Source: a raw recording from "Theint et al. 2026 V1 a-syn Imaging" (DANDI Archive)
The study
The authors inject primary visual cortex (V1) of Thy1-jRGECO1a mice with alpha-synuclein pre-formed fibrils, which seed aggregates like those of Lewy body dementias, or with a control solution, and image awake mice through a cranial window over the following months.

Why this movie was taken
It is one of many recordings of spontaneous and visually evoked activity, here 6 months after injection; the file does not say whether fibrils or control were injected. The mouse is awake and head-fixed; the field is in upper layers of V1. Left: fluorescence of jRGECO1a, a red calcium indicator that brightens in neurons and their processes when they fire; it does not report aggregates. Right: the same field as dF/F over each pixel's 30th percentile in the clip, black 0% to white +60%; faint flickering grain is photon noise. By protocol, gratings in one of 8 directions were shown to the opposite eye for 1 s, with 3 s of gray between; onsets and directions are not in the file. Excerpt of 59.6 s, 150 frames, each averaging 4 raw frames taken at 10 Hz (0.4 s per frame); pixels 1.1 µm. Frames were rigidly aligned; motion in depth remains and bleaching is uncorrected. Contrast is fixed; orientation may be rotated or mirrored.

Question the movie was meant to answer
Which neurons or processes, if any, change in calcium signal during grating viewing, when, and where in the field?

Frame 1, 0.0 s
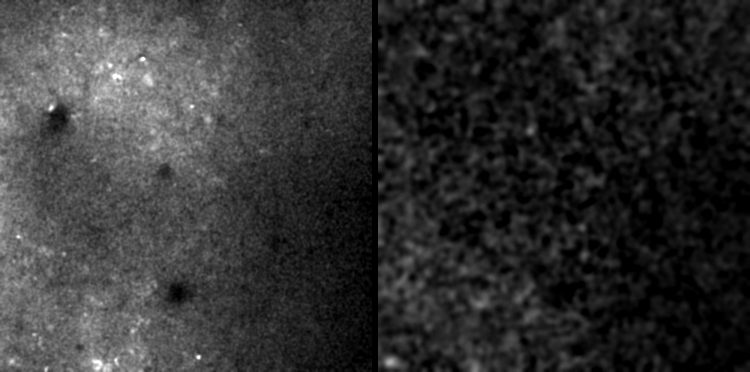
This is a layer of awake mouse visual cortex made mostly of neuropil, the dense felt of dendrites, axons and synapses in upper V1. Thy1 drives jRGECO1a mainly in excitatory neurons. When they spike or receive strong synaptic drive, calcium enters and the indicator brightens. In V1 of Thy1-jRGECO1a lines the signal halves within 0.1 to 0.2 s after a response (PMC6181368), so each 0.4 s frame blends nearby events and a burst can fade in one or two frames. A grating recruits neurons tuned to its direction and also lifts the neuropil, often more reliably than single cells (PMC5519560); arousal and movement can lift the neuropil too. Whether this mouse received fibrils or control is unknown.

Most of the tissue is a diffuse indicator-filled haze, with a few cell-sized profiles in the upper part, one of them ring-shaped like cytoplasm around a dim nucleus. The round dark gaps are probably blood vessels crossing the plane, which lack indicator. The smaller, sharp puncta could be processes, indicator stored in lysosomes, as reported for jRGECO1a (PMC4846379), or lipofuscin; brightness alone does not mean activity. One side is dim, perhaps from overlying vessels or uneven expression, so activity there will be harder to detect.

At this moment the network is near its resting level: dF/F is mostly low and grainy. The neuropil around and beyond the largest lower vessel gap is faintly raised, with one small brighter spot at the field's edge, possibly weak ongoing or decaying activity. One frame cannot tie it to a grating.

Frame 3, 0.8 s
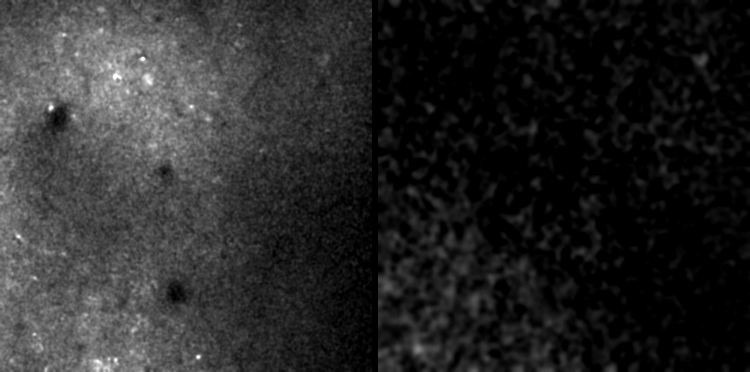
The neuropil settles slightly over this interval rather than mounting a response: the weak haze over much of the field drops by 0.4 s. By 0.8 s only the region around and beyond the largest lower vessel gap is faintly raised again. A change this small could reflect fluctuating synaptic drive or a slight shift in depth, so it does not mark a grating response.

The best candidate for cellular activity is a compact structure among the bright puncta in the upper, well-labelled neuropil. It brightens at 0.4 s and is back near its starting level by 0.8 s, probably a small calcium transient from one or a few spikes in a neurite or small soma, since jRGECO1a can decay that fast. A neighbouring punctum flickers weakly with it, so axial motion remains possible. The edge spot noted at 0.0 s is gone by 0.4 s, and a faint new one in the dim region at 0.8 s is too weak to interpret yet.

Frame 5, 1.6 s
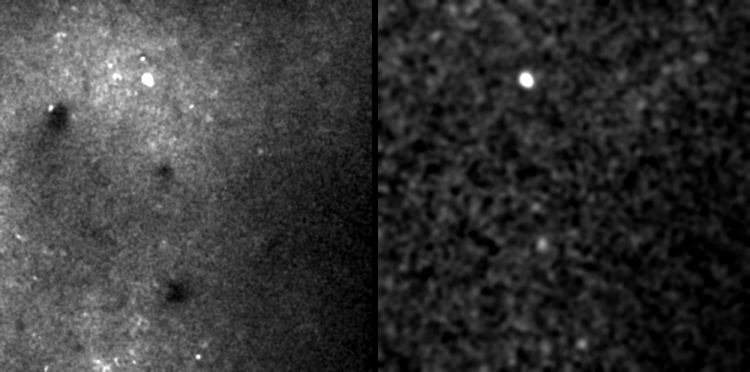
One neuron or thick process now fires strongly, well beyond the weak flicker seen earlier. It is a compact structure among the bright puncta of the upper, well-labelled neuropil, probably the candidate flagged at 0.4 s. It is near baseline at 0.8 s, clearly up at 1.2 s, and past the +60% display limit by 1.6 s. A climb across two frames suggests calcium entering faster than it is cleared, probably a spike train rather than a single spike. Adjacent puncta stay nearly constant, which argues against axial motion and weakens that earlier caveat. Its rounded profile fits a small soma or a thick dendrite cut crosswise.

The neuropil also lifts slightly and almost field-wide at 1.2 s, staying modestly raised at 1.6 s; arousal, visual drive or a depth shift could each do this. Faint spots near the largest lower vessel gap need confirmation. Whether a grating drives the strong response remains open until it repeats on the 4 s cycle.

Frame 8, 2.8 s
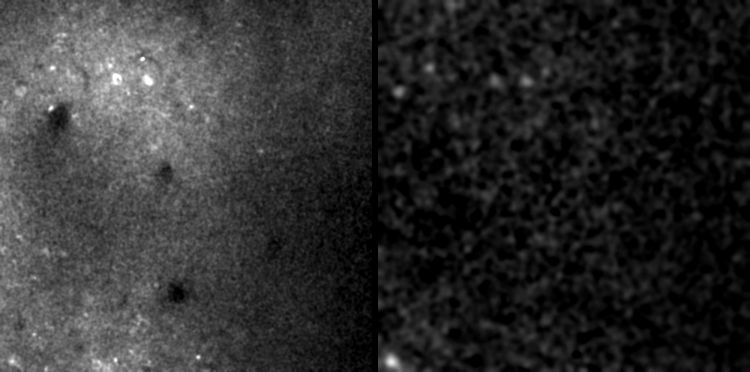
The strongly firing structure among the upper bright puncta holds its calcium high, then lets it go: it stays past the display limit at 1.6 and 2.0 s, shrinks slightly at 2.4 s and is only faintly raised by 2.8 s. Spiking probably continued until about 2.0 to 2.4 s, after which pumps and exchangers cleared the calcium.

Other neurons or processes take part at staggered times. One between the two lower vessel gaps, faint at 1.6 s, is confirmed at 2.0 s and gone by 2.4 s. Another near the edge beside the upper vessel gap rises at 2.0 s, peaks at 2.4 s and is falling at 2.8 s. A corner spot appears only at 2.8 s. Different onsets favour separate sources over one field-wide movement, though the weak joint rise of several upper puncta at 2.8 s may be a depth shift.

The neuropil meanwhile falls back. Its brief lift would fit a 1 s grating, but also an arousal fluctuation.

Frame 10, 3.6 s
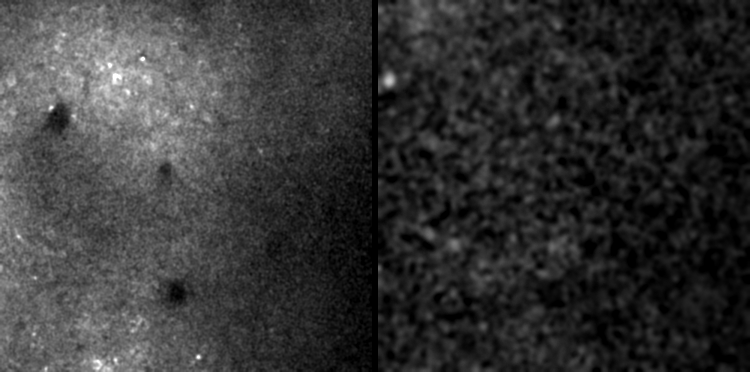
The strongly firing structure among the upper bright puncta finishes recovering, returning near baseline by 3.2 s and staying there at 3.6 s, as expected once spiking stops and calcium is pumped out.

Activity passes to other sources. A small cell-sized structure in the upper neuropil, on the side toward the middle vessel gap, brightens to about 30% at 3.2 s and is fading at 3.6 s, probably a brief transient. Another at the field edge beside the upper vessel gap starts faintly at 3.2 s and is clear by 3.6 s. It sits slightly apart from the one that peaked at 2.4 s, so it is probably a different cell or process.

The neuropil rises again by a few percent across the field as the strong structure falls silent. Static puncta and the main vessel gaps keep their contrast, so the rise looks more like synaptic and dendritic calcium than a change of depth. A grating, arousal or movement could each drive it. No grating-locked response is established yet.

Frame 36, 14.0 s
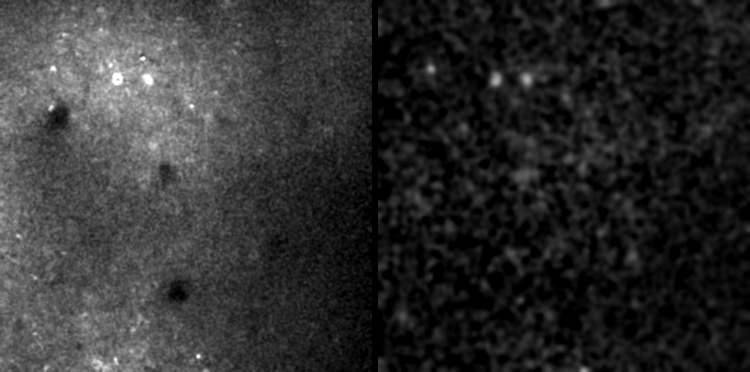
The neuropil begins to show a rhythm, and separate cells fire around it in changing combinations. Its calcium signal lifts field-wide to about 14% at 7.2 s and 12% at 11.2 s, after the smaller rise at 3.2 to 3.6 s. That 4 s spacing is the period of the grating protocol, and gratings do evoke neuropil signals in V1 (PMC5519560). Static puncta and vessel gaps keep their contrast through the lifts, which speaks against depth motion; stimulus-timed arousal or movement remains possible. The 1.2 s lift lies off this schedule.

The largest cellular event falls between two lifts. From 9.6 to 10.4 s at least five cells or processes brighten together, including the compact structure, a neighbour beyond the ring-shaped profile, one beside the middle vessel gap and one between that gap and the bright puncta. This could be a shared spontaneous or behavioural drive.

The compact structure fires at 5.2 to 6.4, 9.6 to 10.8 and 12.8 to 14.0 s, with a dip at 13.2 s, and is quiet at the 7.2 and 11.2 s lifts. The ring-shaped profile, probably a small soma, joins it at 13.6 to 14.0 s. An edge source beside the upper vessel gap is bright at 12.8 and 13.2 s, then goes quiet.

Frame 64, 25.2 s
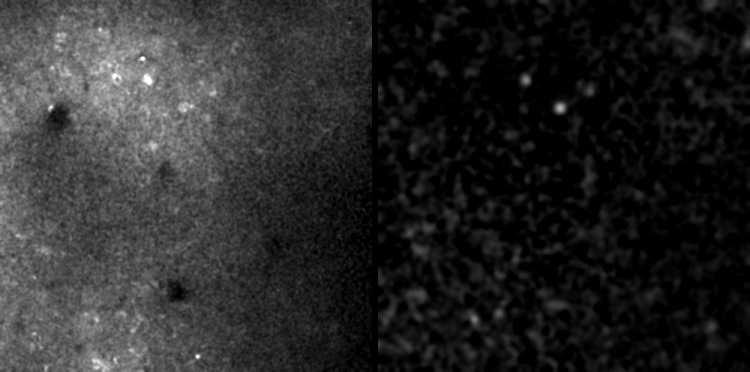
The neuropil keeps its 4 s rhythm, lifting at 15.2 s, mostly in its upper part, then field-wide at 19.2 and 23.2 s, while different cells join each lift. The ring-shaped soma and a cell toward the middle vessel gap fire at 15.2 to 15.6 s. A cell above the upper vessel gap fires at 19.2 to 19.6 s. A neighbour beyond the ring, an edge cell and a source beside the largest lower gap fire at 23.2 to 23.6 s. Changing partners on successive lifts is what direction-tuned neurons would show if the grating direction changed, though the directions are unknown.

The compact structure fires out of step with these lifts: strongly at 14.4 s, weakly at 18.8 s and past the display limit at 22.4 s, each time falling as the neuropil rises. It begins again at 25.2 s. A second cell toward the middle gap is also raised then; it lies close to the 15.2 s cell but is a different one.

At 24.0 s the upper neuropil falls to its floor while the lower part lags. Static puncta and vessel gaps keep their contrast, so this is probably uneven decay of neuropil calcium rather than a tilt of the plane.

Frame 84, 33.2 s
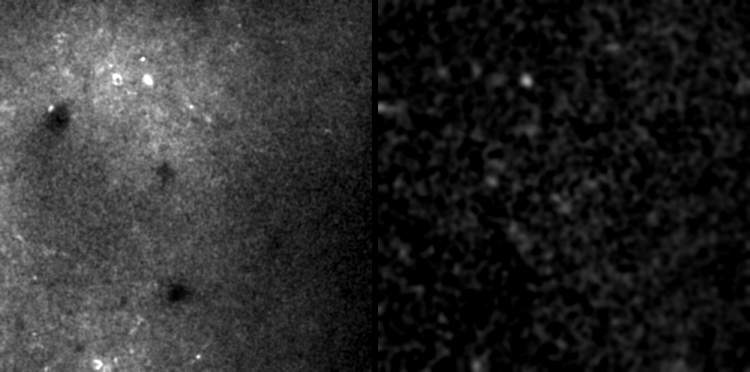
The compact structure, probably one soma, fires in three episodes spaced nearly 4 s apart. It is raised from 25.2 to 26.8 s, jumps past the display limit at 28.8 s and stays active until 30.8 s with a second peak at 30.4 s, then jumps past the limit again at 32.8 s and is already fading at 33.2 s. The ring-shaped neighbour and static puncta change little, so these are real transients. The onsets near 25.2, 28.8 and 32.8 s are 3.6 and 4.0 s apart, so each could mark the same phase of the grating protocol; the 30.4 s peak is a second burst within one episode.

The neuropil lifts at 27.2 s and, more weakly, at 30.8 s. The compact structure is fading at the first and gone just after the second. It therefore appears to fire between neuropil lifts rather than with them, as a cell silenced by gratings or driven at another phase of the trial would.

A source near the lower corner flashes with the 27.2 s lift. Another at the lower edge passes the limit at 32.8 s, off the lift schedule, and may be spontaneous.

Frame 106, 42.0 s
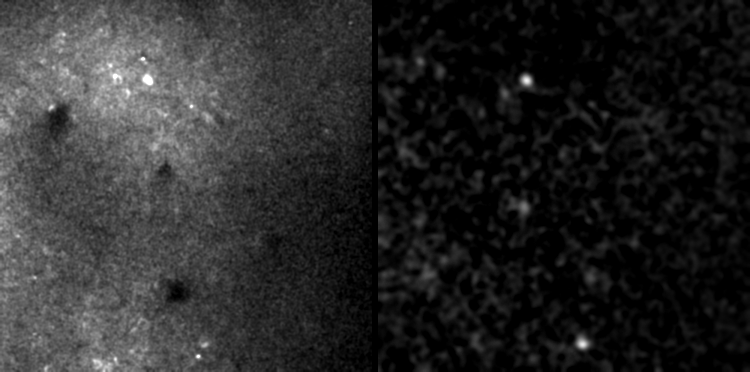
Separate cells take turns around two further neuropil lifts, while the compact structure misses a cycle. It fires again at 34.0 to 34.4 s, flickers at 36.0 s, stays quiet from 36.4 to 41.2 s and restarts at 41.6 to 42.0 s. The ring-shaped neighbour changes independently, and static puncta keep their contrast, so the restart is probably a real spike burst.

The neuropil lifts at 35.2 to 35.6 s and at 38.8 to 39.2 s, keeping the 4 s schedule. Several cells near the upper edge and beside the upper vessel gap brighten at 35.6 s. At 39.2 s a cell above the upper vessel gap and the cell toward the middle gap that fired at 15.2 s brighten strongly; the first is lost by 39.6 s while the second fades. The neuropil collapses in that same step. Calcium clearance after a brief shared drive explains this without a change of depth.

The second cell toward the middle gap, seen at 25.2 s, fires between lifts at 37.2, 38.0 and 40.4 s. Not every cell follows the rhythm, so spontaneous firing continues alongside any visual response.

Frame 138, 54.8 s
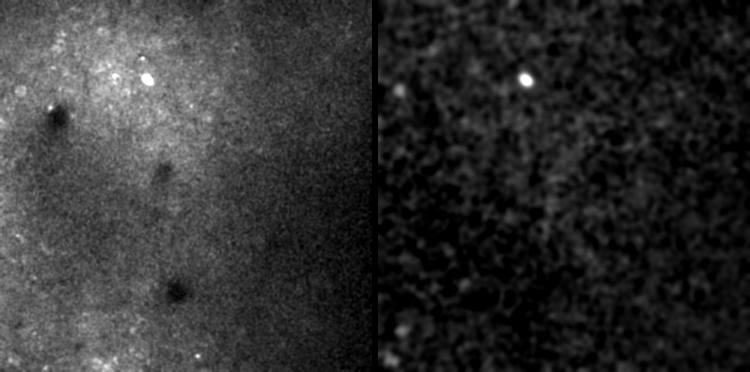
Cells fire in turn on and between the neuropil lifts. At the 47.2 s lift the cell toward the middle vessel gap that fired at 15.2 and 39.2 s passes the display limit. It does so again at 51.2 s, when the neuropil rises only weakly, together with the cell above the upper vessel gap, the same pair as at 39.2 s. Both fade within about 1 s, as calcium clearance would do, while static puncta stay unchanged. A pair recurring at one phase of the 4 s cycle fits shared visual drive.

The strongest event is elsewhere: a soma-sized cell in the lower, well-labelled part more than doubles its fluorescence at 48.8 to 49.6 s, with a smaller neighbour. This falls between lifts and may be spontaneous.

The compact structure fires at 44.8 to 45.6, 49.2 to 50.8 and 52.8 to 53.6 s. At 54.0 s it dips as its ring-shaped neighbour brightens, then passes the limit at 54.4 to 54.8 s while the ring fades. Static puncta and vessel gaps hardly change, and the indicator decays fast enough for this exchange, so two cells are probably alternating. The neuropil begins to rise at 54.8 s.

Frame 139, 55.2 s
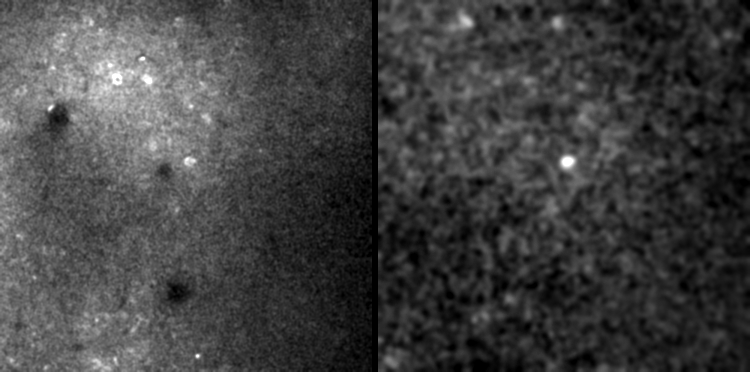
A cell right beside the middle vessel gap jumps from baseline past the display limit within 0.4 s, as a spike burst could produce. It is not the cell that fired at 39.2 and 51.2 s, which lies about 45 µm away toward the bright puncta and stays quiet now; it is the one that joined the 9.6 to 10.0 s event. The compact structure drops to about half its signal over the same step. jRGECO1a in Thy1 lines halves within 0.1 to 0.2 s (PMC6181368), so a cell that stops spiking can fall this far in one frame.

The neuropil rises from about 5% to 13%, most in its upper part, its strongest lift since 7.2 s and exactly four 4 s cycles after 39.2 s. Vessel gaps and static puncta stay comparably sharp, so the lift is probably real calcium in many dendrites and axons. The rise as the compact structure declines repeats their earlier opposition. A grating is the best explanation for the lift; stimulus-timed arousal cannot be excluded.

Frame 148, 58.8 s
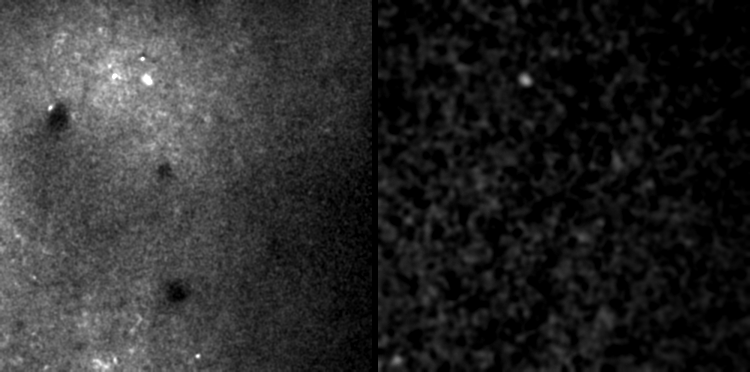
The neuropil lift ends and the compact structure then fires strongly again. At 55.6 s the cell beside the middle vessel gap is still past the display limit, and a neighbour beyond the ring plus several upper cells join late in the lift. The middle-gap cell falls to about half the limit at 56.0 to 56.4 s and is gone by 56.8 s, as calcium is cleared.

The neuropil drops below its usual level at 56.0 to 56.4 s and the compact structure fades almost into it. Static puncta lose only about 15% of their contrast then, so a small depth shift may contribute but cannot explain a loss of most of its signal. The cell was probably nearly silent, possibly inhibited after the lift.

It restarts at 56.8 to 57.2 s, stays past the display limit from 57.6 to 58.4 s and is fading at 58.8 s, while its ring-shaped neighbour stays dim, as a real spike burst followed by clearance would do. This again places its firing between neuropil lifts. If the lifts are grating responses, it fires mostly during gray and falls silent during gratings; without onsets the opposite assignment remains possible.

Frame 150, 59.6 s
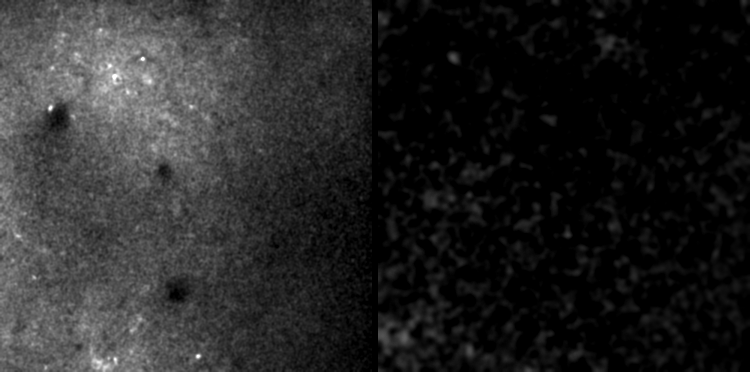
The compact structure ends its burst: calcium falls from clearly raised at 58.8 s to near baseline by 59.2 s and stays there. Its ring-shaped neighbour and the surrounding neuropil change little over that first step, so calcium clearance after spiking probably explains the decline.

The cell above the upper vessel gap brightens weakly at 59.2 s, and so does the source near the lower corner that flashed at 27.2 s. Both are early or gone relative to a full transient by 59.6 s. They appear when the next neuropil lift is due, but the neuropil itself reaches only about 3%, so this cycle's response is weak.

By 59.6 s the upper neuropil falls low while the lower corner stays slightly raised. Static puncta keep their contrast, so the difference is probably uneven neuropil calcium.

The clip ends as it has mostly run: the compact structure falls silent where a neuropil lift is expected. Both follow the 4 s period of the gratings, at different phases. Without onsets, which of them marks the grating itself cannot be proved.

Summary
Upper V1 neuropil surrounds small somata and processes whose jRGECO1a signal rises when they fire and falls as calcium is cleared. The neuropil itself lifts about every 4 s, by up to about 14%: near 3.2, 7.2, 11.2, 15.2, 19.2, 23.2, 27.2, 30.8, 35.6, 39.2, 47.2 and 55.2 s, with weak or missing lifts near 43, 51 and 59 s. Static puncta and vessel gaps keep their contrast through the cycle, so depth motion does not explain the rhythm; a small shift is likely only near 56 s.

The most active cell is one compact structure among the upper bright puncta. It fires in clusters near 2, 6, 10, 14, 19, 22, 26, 30, 33, 42, 45, 50, 54 and 58 s, mostly between neuropil lifts, and is typically falling or silent as they peak. Other cells join briefly. Three separate cells lie toward the middle vessel gap: one at 15.2, 39.2, 47.2 and 51.2 s, one at 20.4, 25.2, 37.2 and 40.4 s, and one beside the gap at 9.6, 36.4 and 55.2 s.

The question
Largely yes, short of proof. The neuropil across the field, and a subset of cells, follow the 4 s grating period. The neuropil peaks in the same 1.2 s window in most of the 15 cycles, and a recording of this mouse without gratings, 3 months after injection, shows no such rhythm. The lift is brief, as a 1 s grating response would be. The cell above the upper vessel gap (7.6, 19.6, 39.2, 51.2 s) and the first middle-gap cell fire with some lifts and not others, as direction-tuned cells would. The compact cell is equally locked but about 0.8 s or more earlier in the cycle, so it probably fires during gray and is silenced by gratings, unless the neuropil lift is a late or offset response. Stimulus-timed arousal or movement could add. A large burst in the lower field at 48.8 to 49.6 s and the joint event at 10 s fall between lifts and may be spontaneous. Direction tuning and any effect of fibrils cannot be judged.

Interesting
1. The compact cell and the neuropil alternate: its signal is high for about 2 s and falls as the neuropil rises. This could be suppression by gratings, or a response to a different part of the trial. Confidence is high for the alternation, low for its cause; aligning 10 Hz frames to stimulus times would decide.

2. Successive lifts recruit different cells, and one pair, above the upper gap and toward the middle gap, fires together at 39.2 and again at 51.2 s. Repeated directions could do this. Confidence is moderate; the direction list would test it.

3. Some small puncta stay bright with little dF/F change, including one just above the compact cell and one near the lower edge. jRGECO1a accumulates in lysosomes as unresponsive fluorescence (PMC4846379, PMC6181368), which fits; lipofuscin is also possible. Confidence is high that they are inactive here, low for identity; spectral imaging with lysosomal or alpha-synuclein staining could identify them.

